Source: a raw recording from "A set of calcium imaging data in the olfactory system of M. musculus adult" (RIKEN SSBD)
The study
In vivo two-photon GCaMP imaging of the adult mouse olfactory system (sensory neurons, their axon terminals, mitral/tufted cells), comparing activity during nasal airflow and during odors at several dilutions.

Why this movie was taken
It is one trial of a series pairing two odors (guaiacol, acetophenone) with periodic or continuous airflow. Here: acetophenone 1:100, continuous airflow instead of sniff pulses (both inferred from file labels; the odor itself may be pulsed). The signal is from mitral/tufted cells, inferred to be dendrites in glomeruli; GCaMP variant not recorded. Both panels show the same 509 x 24 µm strip, 0.66 µm per pixel (enlarged 3x). Top, gray: fluorescence, fixed contrast, gamma 0.8, lightly smoothed. Bottom: dF/F against the 47-52 s mean, 4 µm blur, offset not subtracted: black no change, red +30%, yellow +80%, white +150% or more, blue -25%, cyan -50%. 207 frames, 0.106 s apart, each the mean of 3 scans, covering 47.0-68.8 s of a 76 s recording. Stimulus times are not recorded; onset at about 54 s is inferred from sampled trials of the series. No motion or bleaching correction, so drift or focus shifts can mimic signal changes.

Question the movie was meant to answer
Does mitral/tufted fluorescence change around the odor period under continuous airflow, and if so where, when and in which direction?

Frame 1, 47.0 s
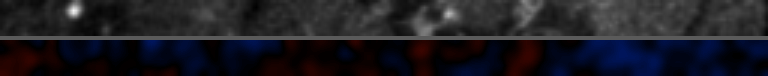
Mitral and tufted cells, the output neurons of the olfactory bulb, are being read out through GCaMP, which brightens as calcium rises during synaptic drive and spiking. In the mouse, sensory neurons sharing one odorant receptor converge on a glomerulus and release glutamate onto the apical dendritic tufts of these cells, while local interneurons inhibit both the terminals and the dendrites. A strip half a millimetre long could cross several glomeruli, each with its own odor tuning, so acetophenone may excite some and suppress others. Sniffing normally packages this input into rhythmic bursts, and airflow alone can drive some sensory neurons; continuous flow tests the odor response without that pacing.

The network appears to be at rest, about 7 s before the inferred odor onset. Fine-textured neuropil, probably dendritic tufts, is interrupted by dark gaps and a few compact bright bodies roughly 10 µm across, perhaps somata or thick dendrites; their brightness may reflect indicator load rather than activity. dF/F departs only weakly from baseline, in small patches of both signs. A broader, slightly low domain covers the textured neuropil toward one end, which could be lower ongoing activity there, but noise or a small focus shift would look the same.

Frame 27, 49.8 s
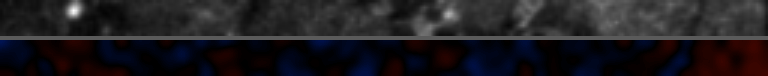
The mitral/tufted network stays at rest, but each dendritic domain flickers on its own: calcium wavers within about 10% of baseline and no region climbs or falls for long. The textured domain I described as slightly low was not in a standing state of lower activity. It is weakly positive by 47.4 s, low again by 48.0 s, reaches about +9% at 48.6 s and is near zero by 49.8 s, while a weak rise now sits in the neuropil at the far end. The compact body beside the dark gap wavers by a similar amount, and the isolated body barely changes.

The two halves of a domain rise and fall together, while neighbouring domains do so almost independently. A focus shift or brain movement should affect neighbours together, and detector noise should not unite a domain, so this is probably spontaneous glutamate release from sensory terminals, or bursts shared by sister cells of one glomerulus. No sniff-like rhythm is evident, whereas recordings of this same strip under periodic airflow show 0.6 s swings at rest. The flicker sets the floor: an odor response must be larger or last longer.

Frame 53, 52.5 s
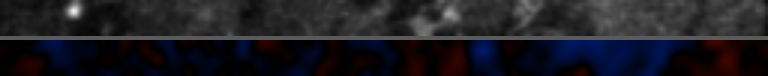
The mitral/tufted dendrites are still at rest, about 1.5 s before the inferred odor onset, and their domains keep flickering separately. Neuropil in the middle of the strip rises by about 6% at 50.2 s and has faded within 0.2 s. The far-end neuropil goes from slightly high at 50.7 s to slightly low by 51.1 s. Reversals of both signs with no shared rhythm are what independent spontaneous input to separate glomeruli would give; a shared focus shift would not leave neighbouring domains out of step.

The textured domain dips by about 10% near 50.5 s and again from 51.9 to 52.4 s, and is still slightly low at 52.5 s. Less spontaneous sensory input or local inhibition could do this, but the domain has dipped and recovered before, so this is not yet suppression.

The compact body beside the dark gap dims by about 12% around 50.7 s and recovers by 51.0 s. It does not change position and the isolated body stays level, so a short pause in this cell's own activity is at least as likely as movement out of focus.

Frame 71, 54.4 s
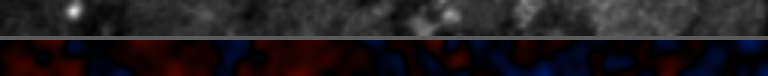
The mitral/tufted dendrites have now passed the inferred odor onset, at about 54 s, without a response. The dip in the textured domain had gone by 52.8 s. It returns briefly, to about -10%, at 53.6 s, stays slightly low until 54.1 s and then swings to about +9% at 54.3 s, so it was neither sustained nor odor-evoked suppression.

The middle neuropil and the stretch beside the isolated body are slightly high at 53.8 s, slightly low around 54.0-54.1 s and weakly high at 54.4 s, always within about 6%. Early odor drive could begin as a faint rise, but these swings start before the inferred onset, reverse within 0.3 s and are no larger than earlier ones. Resting flicker in glomeruli that happen to coincide explains them better than receptor-specific input.

The compact body beside the dark gap rises by about 10% at 52.7 s and again from 53.3 to 53.6 s without changing position, so weak spontaneous activity in this cell is more likely than a sideways shift. Odor delivery, transduction and GCaMP's rise all add delay, so a response could still follow.

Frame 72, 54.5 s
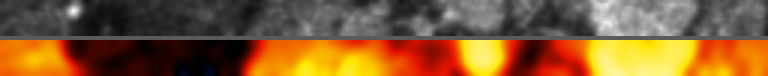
The mitral/tufted dendrites are now strongly excited, and the rise from baseline appears within about 0.1 s. Calcium climbs most in the textured domain and in a narrower patch between two compact bodies, both to nearly +100%, with rises of about +50-60% across the middle, far-end and outermost neuropil. The timing fits acetophenone onset: sensory terminals probably release glutamate nearly synchronously, depolarising the tufts. At 1:100, acetophenone may be recruiting many receptor types, which would explain the breadth.

The roughly 110 µm stretch next to the isolated bright body stays near baseline, with sharp borders. A light leak or shared brightness change should not spare it, and the structures keep their positions, so this is not movement. That stretch could be an untuned glomerulus, or one held down by inhibition, though no clear suppression is visible. It also shared the faint rise at 54.4 s, which supports reading that rise as resting flicker.

A pressure step when the odor valve opens could contribute, since some sensory neurons respond to airflow. It is unlikely to be the main drive to the middle neuropil, which rises far less when guaiacol replaces acetophenone under the same airflow.

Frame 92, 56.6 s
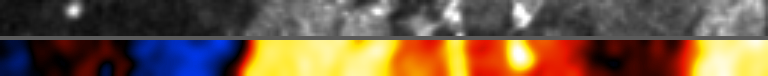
The mitral/tufted dendrites have split into domains with different response time courses, so the broad onset was only the first phase. The textured domain peaks at or above +150% near 54.8 s and is near baseline by 56.6 s. The outermost neuropil peaks then too and reaches baseline by 56.3 s, while the narrow patch between the compact bodies fades more slowly, to about +33%. Sensory adaptation, presynaptic inhibition of terminals, or local inhibition could end these responses.

The middle and far-end neuropil stays excited but pulses together every 0.6 s, peaking at 54.6, 55.3, 55.9 and 56.5 s. The timing is nearly the same in a repeat trial and a guaiacol trial, so odor pulses are likelier than breathing. The compact bodies flanking the narrow patch follow about 0.1 s later. The brighter one builds from about +60% to +140% over successive cycles, so its drive or calcium accumulates.

About two thirds of the stretch I called unresponsive sinks from 54.8 s to about -20% by 55.2 s and stays there. The lag behind excitation fits lateral inhibition, though lost tonic input is at least as likely: in other mouse bulbs, calcium suppression in these cells usually accompanies reduced glutamate input (PMC8059884). The isolated body brightens briefly beside its excited neighbour but keeps its position, which argues against movement.

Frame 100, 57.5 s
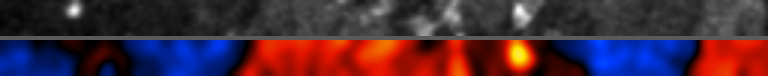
The mitral/tufted dendrites of the textured domain have gone from excitation into suppression. Their calcium slips below baseline by 56.9 s, stalls until 57.2 s, then falls to about -25% by 57.5 s. An undershoot after so strong a response suggests that adaptation has cut the sensory drive below its resting level, or that inhibition now outweighs excitation. Stronger odor often makes glutamate input to these dendrites more rapidly adapting (PMC8059884); depolarisation block of sensory neurons could also silence them. The border with the excited far-end neuropil stays sharp, so bleaching or a shared focus shift is unlikely.

The middle and far-end neuropil dips at 56.8 s, rebounds at 57.1-57.2 s and drops to roughly +30% by 57.5 s. Its 0.6 s cycle holds, and no such rhythm was present before the response began, which favours pulsed odor over residual breathing. The brighter compact body follows this cycle but falls less at the end, probably from slower calcium clearance or continued spiking. The narrow patch beside it continues down to about +10%. The outermost neuropil, beyond the isolated body, slips lower, while the earlier suppressed stretch stays near -20%.

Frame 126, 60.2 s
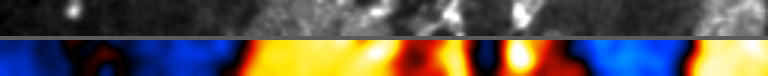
The mitral/tufted network keeps its split: two domains are driven repeatedly while their neighbours stay silenced. Dendrites in the middle and far-end neuropil go through five more cycles, peaking at 57.7, 58.3, 58.9, 59.5 and 60.1 s with lows between, so the 0.6 s pacing is regular. In the middle neuropil the peaks slip only from about +110% to +100%, but the lows sink from about +25% to +16%. The far end reaches about +150% on every cycle, with lows near +30-40%, so its drive does not adapt visibly. A shared pacemaker probably acts on glomeruli with different input strength or adaptation.

The brighter compact body follows the cycle but stays near or above +100%, as expected if calcium accumulates or spiking continues between pulses.

The textured domain deepens to about -33% by 59.3 s. The narrow patch beside the brighter body, strongly excited at onset, reaches baseline around 58.0 s and goes slightly negative from 58.6 s, rising a little with each cycle. It thus repeats the textured domain's reversal about 1-1.5 s later, so adaptation or inhibition acts at different speeds in different glomeruli. The suppressed stretch beside the isolated body is unchanged at about -20%, making general bleaching an unlikely explanation.

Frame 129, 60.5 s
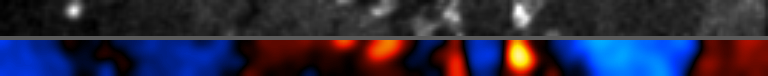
Excitatory drive to the mitral/tufted dendrites falls away almost simultaneously in both excited domains. Calcium in the middle neuropil drops from about +86% to +6% within 0.3 s, while the far end drops from over +120% to about +14%. These domains flank the suppressed textured domain, so their parallel fall supports a shared pacemaker. The speed is that of every earlier downstroke in the 0.6 s cycle, so it probably shows ordinary calcium clearance between pulses and not a special collapse. Only the depth differs: the middle neuropil is slightly below its earlier lows of about +16-20%, and the far end is well below its usual +30-40%. That could mark odor offset or a slightly longer pause; only the next rebound, or its absence, can tell.

The compact bodies decline more slowly. The brighter one still holds about +110% at its core, which suggests slower calcium clearance or residual spiking. Suppression does not lift with the excitation. The textured domain stays near -35%, and the narrow patch beside the brighter body deepens to about -20%, partly perhaps because less out-of-focus glow reaches it.

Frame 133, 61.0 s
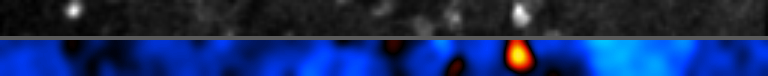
The mitral/tufted dendrites of both excited domains have swung from excitation into suppression. The middle neuropil crosses baseline by 60.7 s and sinks more slowly to about -20 to -25% by 61.0 s, while the far end follows to roughly -20%. A simple end of odor drive should return calcium to its resting level, so this undershoot suggests outlasting inhibition, or sensory terminals releasing less than at rest. The isolated body stays within about 10% of baseline, which argues against general dimming.

No rebound has come about 0.8 s after the last peak, at 60.1 s, although ten peaks had come at 0.6 s intervals. That strongly favours odor offset, and repeat and guaiacol trials lose their odor response at the same time.

The compact bodies now separate. The one in the middle neuropil fades from about +50% to near baseline, whereas the brighter one falls first quickly and then slowly, still near +85% at its core. During the odor this cell lost 60% within 0.2 s between pulses, so slow indicator clearance alone explains the lingering part poorly; continued firing is more likely, though calcium accumulated in the cell could also do it. The textured domain, near -40%, shows no release.

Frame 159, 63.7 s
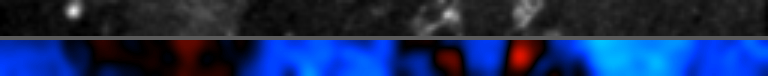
The mitral/tufted dendrites that acetophenone never clearly excited are released from suppression first. The suppressed part of the stretch beside the isolated body steps up from about -17% to -5% around 61.6 s, wavers, then edges above baseline by 63.4-63.7 s. This fits lateral inhibition ending with the odor, or tonic input returning; a weak rebound is possible, but still close to resting flicker.

Domains that had responded stay silenced: the textured domain holds near -40%, the middle neuropil and far end sink to about -30%, and the narrow patch lies near -25%. No drive returns, so odor offset near 60.3 s is now the best reading. Their spontaneous flicker has also nearly vanished, about tenfold smaller than at rest in the textured domain, while the released stretch flickers as before. Bleaching could dim a domain but should not silence its flicker this far, so the resting input or activity of these tufts has probably been shut off. Adapted sensory neurons or lasting local inhibition would do that.

The brighter compact body declines smoothly from about +85% to +30%, with a time constant near 2 s. The other body beside the dark gap and its processes recover from below baseline at about the same time as the stretch. The isolated body keeps its place and nearly its brightness, so this is more likely release from suppression than a focus shift.

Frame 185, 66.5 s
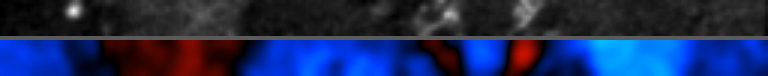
The mitral/tufted dendrites remain in a slow after-state, and suppression is still deepest where acetophenone drove them hardest. The textured domain holds near -40%, the middle neuropil near -30%, the narrow patch near -30% and the outermost neuropil near -25%, about 6 s after the inferred odor offset. Adapted sensory terminals or lasting local inhibition would fit this; a slow focus drift is harder to reconcile with the sharp domain borders and the steady position of the isolated body.

The far-end neuropil has begun to recover, easing from about -30% to -20%, so silencing lifts at different rates in different domains. The stretch beside the isolated body averages about +5-8% from 65.0 to 65.6 s, higher at its centre, so a weak rebound from inhibition is possible, though still near resting flicker. It drops to about -5 to -8% around 64.8 s and again at 66.3 s, returning within about 0.3 s. Its two halves move together and neighbouring domains do not follow, so this is flicker of one glomerulus, not a shared focus shift.

The brighter body levels off near +15-20% at its core. Weak residual firing or a small displacement since baseline could explain this remainder.

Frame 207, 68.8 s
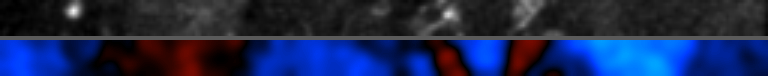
The mitral/tufted network ends the movie still in its after-state, with no new drive and only slow, partial recovery about 8.5 s after the inferred odor offset. The far end eases from about -20% to -15%, the middle neuropil from about -28% to -23%, and the textured domain only to about -36%. Spontaneous flicker begins to return in the middle and far-end neuropil as they recover, which fits resting input coming back. The narrow patch near -30% and the outermost neuropil near -25% show no recovery. Adapted sensory neurons could hold tufts below rest this long, and in anesthetized mice the habituation left by a 30 s odor was mostly peripheral (PMC4585128); lasting local inhibition remains possible. Uncorrected bleaching may add to the loss, but unequal recovery across sharp borders argues against it as the main cause.

The stretch beside the isolated body averages a few percent above baseline and dips to baseline or just below at 66.9, 67.8 and 68.4 s, returning each time. That looks like resting flicker around a slightly raised level, so the rebound stays tentative. The brighter body has changed little, near +10-15% at its core, so its decline has nearly levelled off.

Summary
Mitral and tufted cells carry the bulb's output. Their dendritic tufts receive glutamate from sensory terminals within glomeruli, while local interneurons inhibit terminals and dendrites. Until 54.4 s the tufts only flickered within about 10% of baseline, each domain on its own. At 54.5 s, close to the inferred acetophenone onset, calcium rose across most neuropil within about 0.1 s, then domains diverged. The textured domain reached +150% near 54.8 s, returned to baseline by about 56.7 s and fell to about -25% by 57.5 s; a narrow patch reversed the same way about 1-1.5 s later. The middle and far-end neuropil pulsed ten times at 0.6 s intervals until 60.1 s and fell below baseline by 61.0 s. Part of the stretch beside the isolated body never responded; it sank to about -20% by 55.2 s, began to recover at about 61.6 s and reached baseline by about 63.3 s. Domains that had been excited remained low to the end, most deeply the textured one (-36 to -40%), and lost much of their spontaneous flicker. Adapted sensory input or lasting inhibition probably explains this. One compact body stayed raised for seconds after the neuropil fell.

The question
Largely answered. Fluorescence changes in both directions and by domain: flat at 54.4 s, broadly raised at 54.5-54.8 s, split at 57.5 s into pulsing middle and far-end neuropil and suppressed neighbours, then mostly below baseline at 61.0 s. Suppression outlasts excitation, persisting in several domains at 68.8 s. A repeat trial gives nearly the same result. Sharp borders, unequal recovery, lost flicker and an isolated body within about 10% of baseline argue against drift or bleaching as the main cause, although both may affect small late changes. Guaiacol under the same airflow drives a different pattern, barely raising the middle neuropil, so valve pressure cannot explain the whole map, though it may add to the onset. Stimulus times are unrecorded; offset near 60.3 s is inferred, but odor responses end at the same time in all compared recordings. In one acetophenone trial under periodic airflow, 0.6 s swings are present before odor and return afterwards in the middle and far-end neuropil; here they occur only during the odor period.

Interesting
1. Excited domains pulse together every 0.60 s despite continuous airflow. The rhythm is absent before and after the odor and keeps nearly the same timing in other trials, so pulsed odor is likelier than breathing or a circuit rhythm. The pulses are clear; their source is not recorded. Record valve signals and respiration, and compare steady odor.

2. The textured domain responds strongly, then becomes the most suppressed while its neighbours stay excited. Sensory adaptation, depolarisation block or local inhibition could cause this. In other mouse bulbs, calcium suppression usually accompanied reduced glutamate input (PMC8059884), which favours an input-side cause. The reversal is clear; its mechanism is not. Image sensory terminals alongside the tufts, vary concentration, and block GABA receptors locally.

3. One compact body near the middle neuropil builds up over successive pulses, holds about +85% at 61.0 s, when surrounding neuropil is below baseline, and decays over about 2 s to +10-15%. During odor it could fall much faster, so continued firing is more likely than slow indicator clearance. The persistence is clear, but its identity is unknown. Targeted electrical recording with volumetric imaging could tell.

